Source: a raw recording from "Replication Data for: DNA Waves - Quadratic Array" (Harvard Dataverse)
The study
Cell-free polymer physics. Solutions of purified, stained DNA are driven by pressure through a square array of fixed micropillars. DNA length, concentration, buffer and pressure vary between recordings. Nothing is alive or enzymatically active.

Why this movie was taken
It is one of many conditions, not chosen for what it shows, and may be uneventful. Phage lambda DNA (48.5 kbp), 400 ng/µL in 5x TE with beta-mercaptoethanol (inferred 3%). Driving pressure was changed during recording, 0 to 1000 mbar (from the file name, unit inferred); times of the changes are unknown. Single-view widefield fluorescence, 10x; grey is DNA-bound dye (YOYO-1), roughly following local DNA amount and illumination. The dark lattice is pillars (about 18 µm pitch); walls are also dark. About 2.13 µm/pixel (inferred). 555 frames, 105.3 ms apart, 1.62 to 59.94 s after recording start. The unlit start is removed; raw frames are averaged in time bins, blurring fast motion, and resized. Contrast is fixed within this movie and not comparable with others. Flow direction is not recorded, fluid can pass several pillars between frames, and single molecules are not resolved.

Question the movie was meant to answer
How is DNA fluorescence distributed across the array, and does it change over time while the driving pressure is varied?

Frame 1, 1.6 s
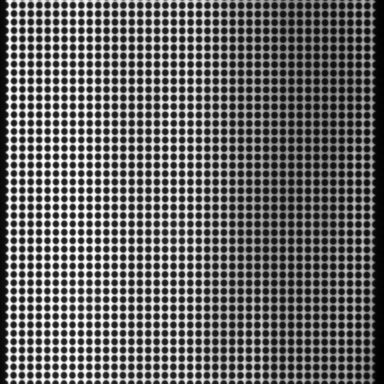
The system is a crowded solution of lambda DNA threading the gaps between fixed pillars. Each 48.5 kbp molecule is a flexible coil roughly a micrometre across at rest, but about 16 µm long if fully stretched, close to the pillar pitch. At 400 ng/µL the same kind of solution is reported to be about four times its overlap concentration, with a relaxation time near 1.4 s [PMC10893274], so neighbouring coils overlap and the solution can store elastic stress. Flow squeezing through gaps and around pillars stretches the molecules, while thermal motion recoils them. In other pillar-array work, when stretching outpaces relaxation, such DNA solutions develop uneven concentration and wave-like patterns. Here pressure is varied to see whether that happens; YOYO-1 reports where DNA lies, though not how single molecules are shaped.

At this moment DNA fills every gap, with similar signal around neighbouring pillars and no bands, waves or deposits at the pillar scale. The only large-scale structure is smooth: fluorescence is strong across one half, falls to a broad minimum between about three-quarters and nine-tenths of the way across, then recovers slightly near the far wall. This trough runs nearly parallel to the side walls. It could be a DNA-poor stream or uneven staining, but uneven illumination could produce it too; an illumination pattern should stay fixed as pressure changes. One frame cannot show whether the solution is moving or at rest.

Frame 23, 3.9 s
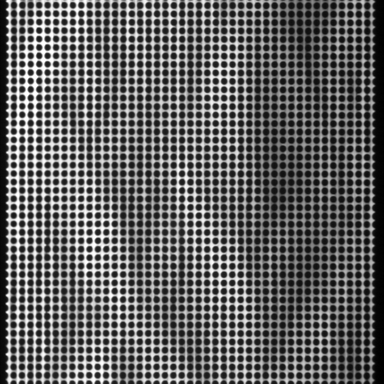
The DNA solution starts from rest and becomes strongly uneven within about half a second, most likely because a pressure rise drove it hard enough to stretch its overlapping coils faster than they could relax. Until about 2.2 s the pattern is motionless. Between 2.2 and 2.4 s fluorescence falls by about 5% over the whole field, then DNA leaves the gaps between successive pillars of a column, where signal drops to about 60% of that between columns by 2.7 s. Such DNA-depleted dead zones are reported as the first response to rising flow in similar arrays [PMC10603618], and their orientation shows that flow runs parallel to the side walls. From about 2.8 s this regular striping gives way to irregular DNA-rich and DNA-poor patches many pillars wide, some slanting across columns, and the gaps partly refill.

The patches travel in one direction along the walls at roughly 0.6 mm/s and deform as they go. Stored elastic stress probably destabilises the flow and drives DNA between lanes, although unevenly mixed solution arriving from upstream could add patches.

The broad trough persists, but its edge is now ragged and displaced, so fixed illumination cannot explain all of its present shape.

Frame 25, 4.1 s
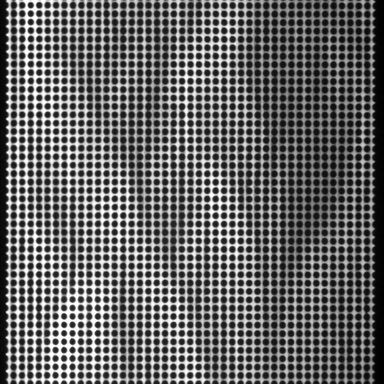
The DNA pattern is clearly being carried along the axis parallel to the side walls. Several DNA-poor streaks keep their outline while moving about eight pillar pitches in one direction over 0.2 s, and a DNA-rich patch enters from the opposite end of the field and follows them. Patterns in the strongly fluorescent half move at roughly 0.7 mm/s, if the labelled timing holds, and those beside the far wall at nearer 0.5 mm/s. That is the speed of the pattern, which may differ from the fluid's if the patches are waves rather than parcels of solution.

The patches also deform as they travel, and the DNA-poorest part of the trough now lies nearer the far wall. Much of the unevenness is therefore probably made or brought in upstream, then reshaped by unequal lane speeds and elastic stress in stretched, overlapping coils. Uneven illumination may still deepen the trough, but it cannot produce these moving patches.

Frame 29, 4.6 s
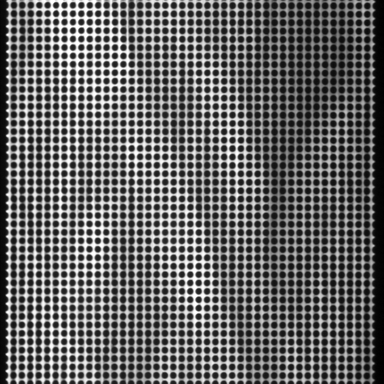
The flow keeps renewing the DNA pattern: DNA-poor streaks that occupied the middle columns move off toward the outlet end, and DNA-rich solution takes their place. The broad rich patch that had just entered the strongly fluorescent half advances about a third of the field's length in half a second, some 12 to 17 pillar pitches, in the same direction and at much the same speed as before. Another rich patch ahead of it reaches the outlet end. Neither shows reversal or a return to uniform DNA, so pressure is probably still driving the solution.

The rich–poor boundary slants across many columns. As it passes, the DNA-poor zone appears to shift sideways, which needs little true cross-flow. Unequal lane speeds or obliquely arranged elastic waves could both produce that slant.

The poorest part of the trough also moves downstream, leaving a narrower dark streak behind. This strengthens the case for real DNA depletion there, although fixed shading could explain why that side stays dim throughout.

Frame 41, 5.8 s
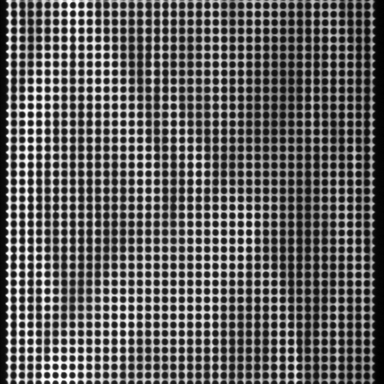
The DNA solution keeps flowing the same way at much the same pace, so the pressure is probably being held. In the last 0.2 s, patterns in the strongly fluorescent half advance about seven pillar pitches and those in the middle columns about six. At those speeds a pattern crosses the field in roughly a second and a half, so most of the unevenness now present has entered or formed since the last note. The instability, or the uneven upstream supply, is therefore continuing, not a one-off response to start-up.

The newer DNA-poor streaks are narrower and slant in opposite senses on the two sides of the middle columns. One sideways shear or a single oblique wave train would not easily give both slants; several interacting elastic disturbances might.

The deep depletion near the outlet has washed out and weaker, shifting poor patches have replaced it. Most of that trough's depth was therefore real DNA depletion, over a remaining dimness that shading could explain.

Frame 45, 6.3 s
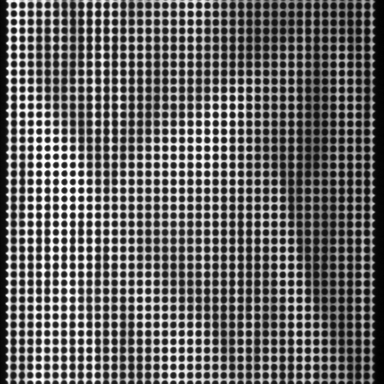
Flow carries the DNA pattern on in the same direction, but adjoining lanes move at different rates. In the strongly fluorescent half the tapered tail of a DNA-poor zone retreats and a DNA-rich patch fills the space behind it; patterns there advance up to about 16 pillar pitches in a little over 0.4 s. A rich patch beyond the middle columns covers only about 13 pitches, and patterns toward the far wall fewer still. This supports unequal lane speeds shearing the patches into slanted, tapered forms. One possibility is that stretched, overlapping coils resist flow more in some lanes than in others, but patches reshaping as they move could give the same impression.

Near the far wall, the earlier poor patch is leaving at the outlet end while another depleted streak deepens. It slants toward that wall upstream, with DNA-rich solution sharply alongside. Deep depletion has thus returned to this side after weakening, so it is probably renewed from upstream; fixed shading may add to its dimness but cannot make its changing edge. Nothing indicates a pressure change.

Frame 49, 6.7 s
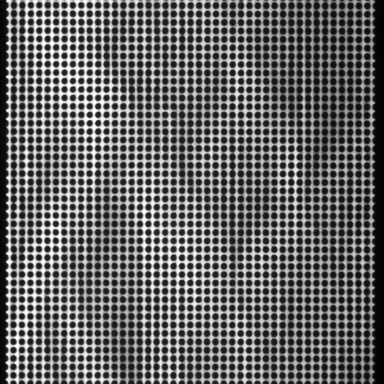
The driven DNA solution keeps flowing the same way and keeps reorganising, with no sign of a pressure change. Near the far wall, the upstream tail of the deep DNA-poor streak moves about 14 pillar pitches toward the outlet in 0.4 s, and moderately richer solution fills the columns behind it. In the strongly fluorescent half, the rich patch advances more slowly, roughly 11 or 12 pitches, while spreading a few columns toward the middle. So far the far-wall lanes have usually carried the pattern more slowly; their brief catching-up here shows that speed also shifts with the patches, or reflects their reshaping.

Upstream of that rich patch, a faint DNA-poor area becomes broader and darker as it travels, losing about a sixth of its signal in 0.3 s when followed at the pattern's own speed. Because it strengthens within the array, the unevenness is probably being amplified here, perhaps by elastic stress diverting DNA into neighbouring lanes. Poorer solution arriving from upstream or between imaged planes could also contribute, and these views cannot separate the two.

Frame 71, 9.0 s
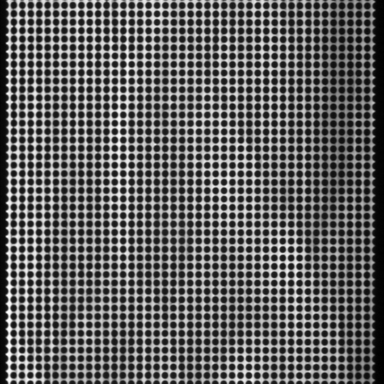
The DNA solution is slowing down, and as it slows its patches fade. Near 7.1 s, dense solution in the middle columns still borders a broad depletion that reaches the far wall, and the pattern moves at nearly 0.6 mm/s. By 7.8 s that depletion has largely left toward the outlet and the speed has dropped to about 0.4 mm/s. New rich and poor patches follow, but from 8.6 s they are fainter, and by 9.0 s only shallow lanes remain across most of the array while the pattern creeps at under 0.2 mm/s, a third of its earlier pace.

Coils of this size diffuse too slowly to even out patches many pillars wide in half a second. More uniform solution has probably been carried in as a weaker drive stretches the coils less, so elastic stress no longer makes new patches. The falling speed argues against a quiet spell at constant pressure. Flow still continues: near the far wall, a rich patch and the poor streak beside it advance roughly 6 pitches in the last 0.4 s.

That poor streak now hugs the wall, while DNA-rich solution occupies columns around the original trough, so fixed shading explains only part of that trough.

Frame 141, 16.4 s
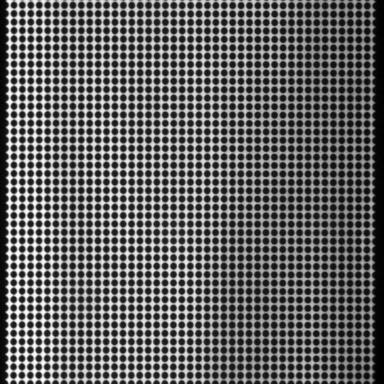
The DNA solution coasts almost to a stop and settles into a smooth distribution. Its remaining faint texture moves at about 0.15 mm/s at 9.5 s, 0.04 mm/s at 12 s, and only a few micrometres per second by 15 to 16 s, the speed falling by half roughly every one and a half seconds. Faint rich areas survive at 10.3 s and are largely gone by 11.4 s. By 12.7 s, a broad DNA-rich half grades into a poorer zone along the far-wall side, and their oblique boundary barely shifts from 13.9 to 16.4 s.

The drive has therefore fallen off, and coils can relax between pillars within the second or so reported for this solution [PMC10893274], so elastic stress no longer renews the patches. The gradual stop could reflect slowly venting pressure, or recoil of compliant tubing and channel. What remains is a gradient that diffusion cannot erase in seconds; steady flow supplying the same profile is ruled out, because the texture within it freezes in place.

The far-wall side is dim again in the calm, which favours some fixed shading, though the oblique edge still points to real depletion.

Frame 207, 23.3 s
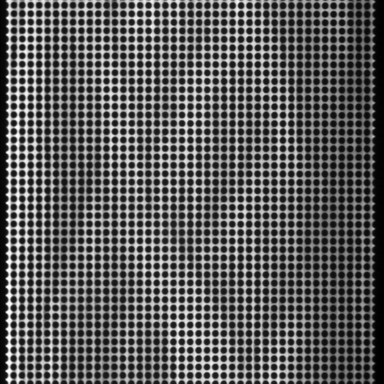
The driven DNA solution becomes unstable a second time, so the calm was a reversible, undriven state rather than a lasting change in the DNA. The pattern is almost motionless until 17.3 s. Fluorescence then dims by about 5% over the whole field, DNA leaves the gaps between successive pillars by 17.8 s, and irregular patches many pillars wide appear from about 17.9 s, the same sequence as at the first onset. The pressure was probably raised at about 17.3 s, stretching the overlapping coils faster than they relax. Unevenly mixed solution from upstream could add to the pattern, but the change is too abrupt for diffusion. Patches travel the same way as before, again at roughly 0.5 to 0.6 mm/s and faster near the strongly fluorescent wall.

From about 22 s the flow slows again, and by 23.3 s the patches are fainter and move at only about half their earlier speed. Narrow lanes and DNA-poor gaps between successive pillars remain, so the drive is probably falling rather than off. The far-wall side is usually dimmer, consistent with some fixed shading beneath the changing depletion.

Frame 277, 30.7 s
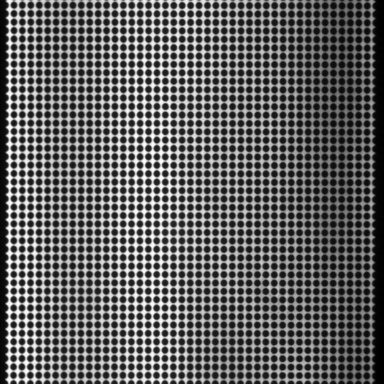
The DNA solution coasts to a second stop, so the fading at 23.3 s was the start of a falling drive rather than a quiet spell. At 24.6 s, a slanting DNA-rich lane still runs through the middle columns beside a poorer lane, moving at about 0.15 mm/s. By 25.7 s these contrasts have softened, and by 27.0 s, at about 0.05 mm/s, the narrow lanes and DNA-poor gaps between successive pillars are gone. Weaker flow probably lets the coils recoil and DNA refill the pillar dead zones, so stress no longer renews the patches.

From 28.3 to 30.7 s the distribution barely changes as residual motion dies from about 20 to a few micrometres per second. A broad DNA-rich band just short of the middle now lies nearly parallel to the walls. It is unevenness left by the active phase or by the last solution carried in, which diffusion cannot erase in seconds.

The far-wall side is again dimmest, as in the first calm, which favours fixed shading or a repeatedly supplied poor stream. In both phases flow fell to half speed about 6 s after its onset, hinting at a repeated pressure pulse.

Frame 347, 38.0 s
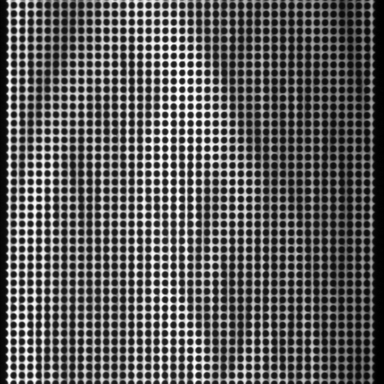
The DNA solution rests for more than six further seconds, then turns unstable a third time from 37.3 s. Between 33 and 37 s its faint texture moves less than half a micrometre per second, so the rich band persists without flow. The solution is not quite inert: signal in the gaps between successive pillars rises from about 82% to 90% of that between columns, as if DNA diffused a few micrometres back into them.

At 37.3 s fluorescence dims by about 5% over the whole field, the gaps between successive pillars lose DNA by 37.7 s, and slanting patches appear at 37.9 s. By 38.0 s two depleted zones slant in opposite senses either side of a DNA-rich middle, like the opposed slants at 5.8 s, and the pattern moves the same way as before at roughly 0.5 mm/s. The pressure was probably raised again, stretching the overlapping coils faster than they relax; uneven solution from upstream may add to the patches. The repeatable sequence fits a response to drive rather than lasting damage or clogging. Onsets are about 15 and then 20 s apart, so any pressure cycle is not strictly regular.

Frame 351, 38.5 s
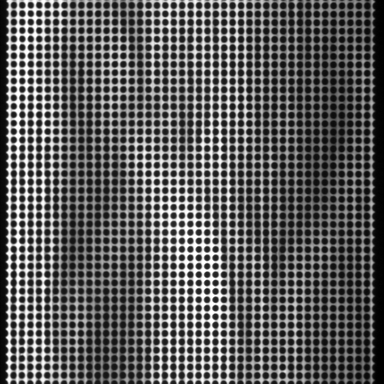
The DNA solution is flowing under renewed drive, and its unevenness is growing as it moves. Rich and poor patches all travel parallel to the side walls, in one direction. A narrow DNA-poor streak in the middle columns advances roughly ten pillar pitches in about 0.3 s, near 0.55 mm/s, the same as the middle columns in the first active phase; patterns beside the strongly fluorescent wall are faster, near 0.7 mm/s. The slanting rich patch seen at 38.0 s leaves ahead of them.

Behind them, a depletion entering the strongly fluorescent half broadens and darkens, while the middle columns beside it become a dense band with a sharpening edge. There DNA now fills the gaps between successive pillars, so the fine lanes are giving way to patches many pillars wide, as at the first onset. This probably reflects elastic stress diverting stretched, overlapping coils into neighbouring lanes, but much of the pattern has entered from upstream, so uneven supply remains possible. Near the far wall, the deepest depletion also moves along, so fixed shading cannot account for its shape.

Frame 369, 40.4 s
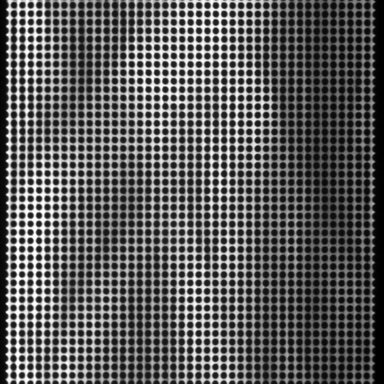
The DNA solution stays strongly driven and now sorts into two broad streams, a DNA-rich middle and a deep DNA-poor zone along the far-wall side. The dense middle band breaks into successive rich patches. Patterns in these columns advance about 10 pillar pitches between 39.1 and 39.4 s, again close to 0.55 mm/s, so the drive seems to have reached the same level as in the earlier active phases.

From about 39.4 s the depleted stream broadens, and its boundary stays in much the same columns while bulges travel along it. This suggests a poor stream repeatedly supplied from upstream, perhaps sharpened by stretched coils moving into the richer lanes; fixed shading may add to its dimness. Depletion in the strongly fluorescent half instead fades by 39.7 s, then re-enters as a slanting streak at 40.0 s. The unevenness is therefore still being renewed, with no sign of the drive falling.

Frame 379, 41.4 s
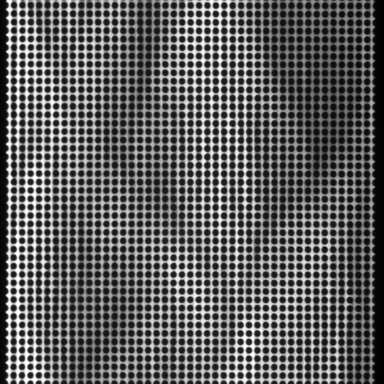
The DNA solution stays strongly driven, and its two-stream arrangement breaks down as DNA-rich solution enters the far-wall side from upstream. The deep poor zone there still spans the field until 40.7 s. From 40.9 s a rich front replaces it, advancing roughly 14 pillar pitches in 0.5 s, and by 41.4 s rich solution fills the upstream half of those columns, save a dim strip beside the wall. The poor stream I described at 40.4 s was therefore long but temporary. Those columns can shine nearly as strongly as the middle, so fixed shading explains little of their earlier dimness.

Meanwhile, a poor streak in the middle columns moves about 11 pitches downstream in the last 0.3 s, and new depletion enters the strongly fluorescent half. The tails of the two older poor zones taper toward the rich middle with opposite slants. Unequal lane speeds or interacting elastic disturbances among stretched, overlapping coils could probably produce this, acting on unevenness carried in from upstream.

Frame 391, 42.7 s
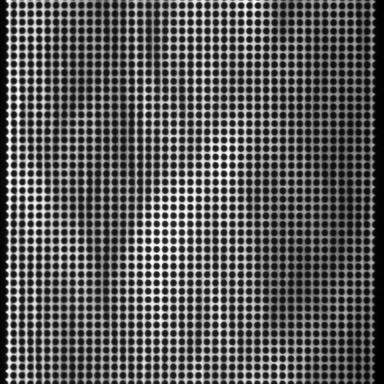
The DNA solution stays strongly driven for most of this interval: depletion leaves the far-wall side and then returns to it within about a second. The deep poor zone clears at the outlet end by about 41.8 s, and the rich solution behind it soon passes too. From about 42.0 s those columns dim again, and by 42.7 s a broad poor zone with a darker patch upstream occupies them. The supply or the instability probably favours depletion there intermittently; fixed shading may deepen it.

In the strongly fluorescent half, a dense patch enters along the near wall, stretches into a narrow lane and weakens by 42.5 s. The poor zone beside it spans the field by 42.3 s, then tapers upstream as a slanting rich patch follows. That patch advances about six pillar pitches in the last 0.2 s, near 0.5 mm/s, and patterns beside the far wall now move at only about 0.3 mm/s. The pace has therefore begun to slip, and the drive may be starting to fall. Unequal lane speeds could draw out these patches, while elastic stress in stretched, overlapping coils may help renew them.

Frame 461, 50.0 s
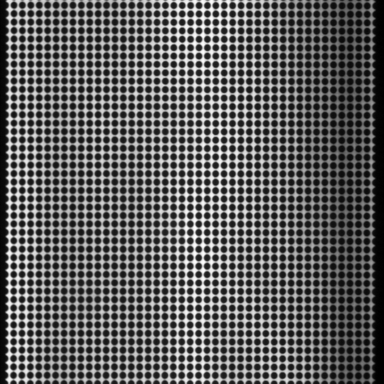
The DNA solution coasts to a third stop, probably because the drive fell again and let the stretched, overlapping coils recoil. At 43.9 s, with the pattern moving at about 0.2 mm/s, DNA-poor streaks and pillar dead zones still cut the strongly fluorescent half. At 45.1 s only a faint streak remains there, and by 46.4 s DNA again fills the gaps between successive pillars. Flow fell to half speed about 6 s after its onset, as in the first two phases, which strengthens the case for repeated pressure pulses. The patches fade over seconds, far slower than they appear, because the flow itself decays gradually: speed halves every one and a half to two seconds, as after the earlier phases, while old unevenness is carried away ever more slowly.

The dim far-wall zone widens between 46.4 and 47.6 s as solution still creeps past at some 0.05 to 0.1 mm/s, so its dimness is not all fixed shading. From 47.6 to 50.0 s that creep dies to a few micrometres per second and the distribution changes little: a DNA-rich band at about mid-width runs nearly parallel to the walls, as in the second calm. It is probably solution stranded there as the flow stopped.

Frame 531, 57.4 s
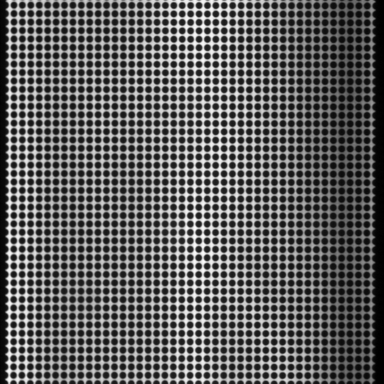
The DNA solution rests throughout, so the drive is probably off. The DNA-rich band at mid-width keeps its place and shape, no patches or lanes return, and from 53 to 57 s the faint texture within the band moves less than half a micrometre per second. Steady flow carrying the same profile would sweep that texture along, so the solution is effectively at rest. This calm has now lasted about 10 s, much like the second and longer than the first.

The relaxed coils do not regenerate the unevenness, but neither do they erase what the active phase left. Crowded lambda DNA would probably diffuse only a few micrometres in this time, while the band is many pillar pitches wide. Diffusion does show at the smallest scale: signal in the gaps between successive pillars recovers slowly, from about 81% to 89% of that between columns, probably as DNA creeps back into spaces depleted while the flow died away.

The dimmest columns are now confined close to the far wall, whereas at the start the dim zone spread back to about three-quarters of the way across. Real depletion therefore probably persists near that wall, over whatever fixed shading contributes.

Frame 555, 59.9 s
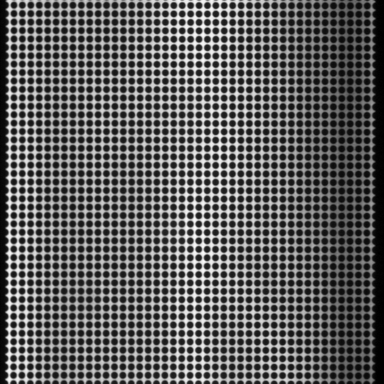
The DNA solution does not visibly change: the mid-width rich band and the dim zone close to the far wall stay where they were, and the gaps between pillars stay filled. No fourth unstable phase begins before the recording ends, so the drive has probably stayed off. This calm, at least 12 s long, is the longest of the three.

Across the whole movie, DNA alternates between moving patches and a smooth, resting profile graded across the array. That reversibility fits overlapping coils that stretch under strong drive and recoil when it weakens, though unrecorded pressure steps and uneven upstream supply leave the cause inferred. The smooth profile differs between calms, so each active phase probably leaves its own DNA distribution where the flow happens to stop, and diffusion cannot erase it in these seconds.

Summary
This cell-free solution of overlapping lambda DNA coils threads a fixed pillar array. Strong flow should stretch coils faster than they recoil, storing elastic stress that can destabilise flow and redistribute DNA; stretching itself is not resolved here. The solution starts at rest. At about 2.25, 17.3 and 37.3 s it is set moving, and each time the same sequence follows within about a second: the whole field dims by about 5%, DNA leaves the gaps between successive pillars, then irregular rich and poor patches many pillars wide appear. In all three active phases patches travel the same way along the side walls, at about 0.55 mm/s overall and from nearly 0.7 mm/s near one wall to 0.5 mm/s near the other, while deforming and being replaced. About 6 s after each onset the speed has fallen to half. It keeps halving every one and a half to two seconds, the patches fade, and the DNA comes nearly to rest by about 16, 31 and 51 s. The last calm runs to the end. Pressure pulses probably drove this cycle, although unevenly mixed solution from upstream may have contributed.

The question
DNA distribution clearly changes over time, reversibly, three times. In calm periods DNA fills the gaps almost evenly at the pillar scale but is graded across the array (1.6, 59.9 s). In active periods it forms moving rich and poor patches, slanted streaks and depleted gaps behind and ahead of pillars (6.3, 41.4 s). Far-side columns are dimmer on average in every phase, yet part of them locally matches the middle at 41.4 s, so fixed illumination cannot explain all of that dimness. The movie answers the distribution question clearly. Its link to pressure is strong but inferred: the pressure log is missing, yet motion starts abruptly before each pattern and the pattern fades as motion dies.

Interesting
First, calm profiles differ: at 1.6 s the dim zone spreads from about three-quarters across almost to the far wall, whereas by 59.9 s a rich band occupies mid-width and the dimmest columns lie close to that wall. Each flow probably strands a different DNA distribution as it stops, which diffusion cannot erase. In similar devices, lengthwise stripes are attributed to uneven sample and focusing in the inlet channels [PMC10893274]. The change is clear, its cause moderately likely; bleaching is unlikely, because brightness does not fall during the long calms. Imaging the inlet with a flat-field dye reference would test this.

Second, patches appear within about half a second to a second but fade over several seconds, because the flow decays gradually. That asymmetry is clear in all three cycles. Slow pressure venting or recoil of compliant tubing could cause the decay; it is somewhat slower than the 1.4 s relaxation time reported for lambda DNA in this solution [PMC10893274]. Synchronised pressure logging and tracer beads would separate these, and show whether patches move at the fluid's speed.

Third, poor zones slanted oppositely either side of a rich middle (5.8, 38.0, 41.4 s), suggesting interacting elastic disturbances or the unequal lane speeds measured here. The slants are visible; the mechanism is speculative. Bead velocimetry, imaging at the array entrance and shorter or dilute DNA controls would help.

